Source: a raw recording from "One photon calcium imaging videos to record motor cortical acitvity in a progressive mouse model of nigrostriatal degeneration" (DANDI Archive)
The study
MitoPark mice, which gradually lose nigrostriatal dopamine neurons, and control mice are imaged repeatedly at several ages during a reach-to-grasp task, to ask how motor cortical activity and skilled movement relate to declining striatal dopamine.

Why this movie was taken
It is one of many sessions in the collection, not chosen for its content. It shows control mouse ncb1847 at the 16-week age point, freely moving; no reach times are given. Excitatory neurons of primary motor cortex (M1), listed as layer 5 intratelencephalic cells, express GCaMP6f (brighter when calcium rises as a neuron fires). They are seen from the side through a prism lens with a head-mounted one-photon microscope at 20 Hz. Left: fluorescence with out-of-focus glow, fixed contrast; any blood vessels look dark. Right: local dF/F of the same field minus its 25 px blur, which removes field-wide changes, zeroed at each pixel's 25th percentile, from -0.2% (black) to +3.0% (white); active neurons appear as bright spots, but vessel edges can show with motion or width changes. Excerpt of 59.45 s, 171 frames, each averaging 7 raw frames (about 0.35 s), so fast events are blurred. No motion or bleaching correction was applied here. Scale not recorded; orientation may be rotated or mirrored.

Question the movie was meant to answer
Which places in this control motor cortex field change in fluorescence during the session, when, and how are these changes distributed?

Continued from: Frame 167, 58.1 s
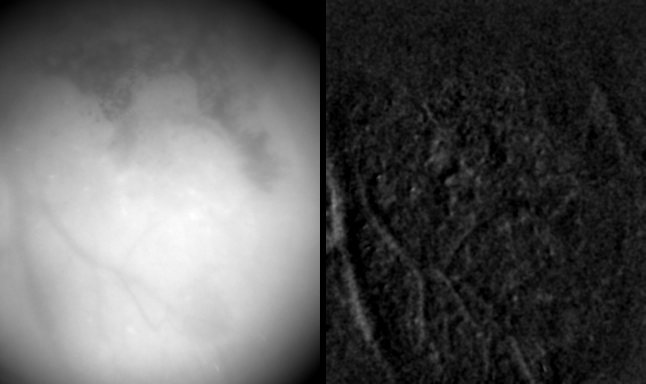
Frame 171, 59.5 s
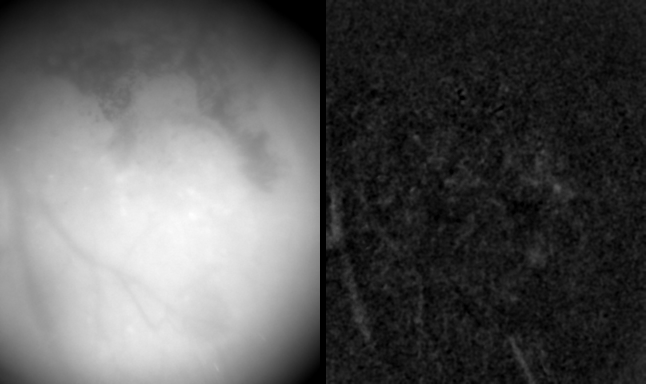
The M1 population ends the excerpt close to silence, with only a few neurons firing weakly and briefly. Vessel edges still dominate at 58.4 s but largely subside by 58.8 s, when two compact sites in the middle of the field stand out, probably somata. Both soften at 59.1 s and are lost by 59.5 s, as expected if calcium is cleared after a short burst, although displacement could have hidden an earlier start.

Near the dark margin, a small signal holds from 58.8 to 59.1 s, at the cell that was active at 49.0 and 50.4 s. The spot at 59.5 s lies several cell widths away, at a site that was active at 14.3 and 38.1 s, so a different, repeatedly recruited neuron is probably firing. A site farther from that margin is compact at 58.8 s, indistinct at 59.1 s and broader at 59.5 s, perhaps weak renewed firing in a slightly out-of-focus soma.

The main vessel edges remain faintly bright, so some shift persists, while the short vessel stretch at the field edge is still bright along its centre ten seconds after it changed. No strong episode resumes, and without reach times this quiet cannot be tied to behaviour.

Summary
Excitatory M1 neurons in this control mouse fire in sparse, staggered episodes. Each burst lets calcium in through voltage-gated channels and brightens GCaMP6f, and the signal fades as calcium is cleared. An isolated cell is active at 0.0 s, and another, already rising then, dominates from about 1.0 to 9.4 s, probably through repeated spiking, and dims by 10.1 s. A far-side neuron bursts at 10.8–11.9 s, and a separate cell right beside the long-active one fires at 11.9 s. The field is nearly quiet at 15.7–17.8 s. Single strong episodes follow at 18.5–19.9 s and 29.7–32.2 s, with the far-side neuron active again at 22.4–23.8 s and several scattered cells at 33.2–34.3 s. Three cells switch on together at 44.8 s. A group led by the distant cell of 33.2 s is active from 47.9 s and fades by 52.5 s; its lead neuron fires again at 54.9 s. Brief, weak episodes continue until the field is nearly quiet at 59.5 s. Repeated tissue displacement, as at 42.7 s, can hide or mimic weak firing. Dopamine was not measured, and nothing here shows one neuron driving another.

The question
The movie answers this partly. Secure changes are compact and mostly soma-like, and many lie between the main vessels and the dark margin, on the side away from those vessels; the isolated cell, active at 0.0 s and again at 34.3 s, is an exception. Episodes last from under one second to more than nine, and neighbours often peak at different times. Several sites are recruited repeatedly: the cell beside the long-active one at 11.9, 18.9 and 33.2 s, the far-side neuron at 7.3, 11 and 23 s, and the lead neuron at 33.2, 49 and 54.9 s. The clearest frames are 11.2, 18.5, 31.1, 45.1 and 49.7–50.4 s; 16.1 and 59.5 s show near-quiet. Specks and most vessel edges at 19.6, 42.7 and 56.7 s reflect displacement, but one short vessel stretch at the field edge brightens from about 47 s and stays bright to the end. Local dF/F removes field-wide changes, so global activity cannot be judged, and without reach times none of this can be tied to movement.

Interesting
First, one neuron holds more than half its peak signal from 0.0 to 9.4 s, and may have started earlier, while most episodes are shorter. This could mean sustained drive to that cell, but slow calcium handling could contribute. A close neighbour overlaps it but follows its own time course, so overlap alone is not the cause. Confidence is moderate; full-rate, motion-corrected traces and electrophysiology would test it.

Second, neighbours often seem to take turns, yet three cells rise within one 0.35 s frame at 44.8 s. Across 27 sites, neighbouring cells are not anticorrelated, and overall co-activity does not exceed what randomly time-shifted traces give, so this minute gives no support for local competition and chance remains enough to explain the turn-taking. Confidence in any circuit reading is low. Longer recordings, with pairwise correlations compared across distance and behaviour, would test it.

Third, one vessel stretch brightens along its centre by about 0.4% dF/F above its surroundings, compared with under 0.1% before 46 s. It rises as the late group of cells becomes active, is near its full level by 49.7 s and lasts ten seconds, even when the tissue is still, so sideways displacement does not explain it, although it does explain most other vessel edges. In other work blood absorbs both excitation and emission light, and vessels constrict, dilate or change oxygenation [PMC12119086], so narrowing or less absorbing blood is a plausible cause; a change of focus is another. Whether it relates to activity or arousal is a guess from one event. Measuring vessel diameter at full rate with a calcium-independent reference signal would separate these explanations.

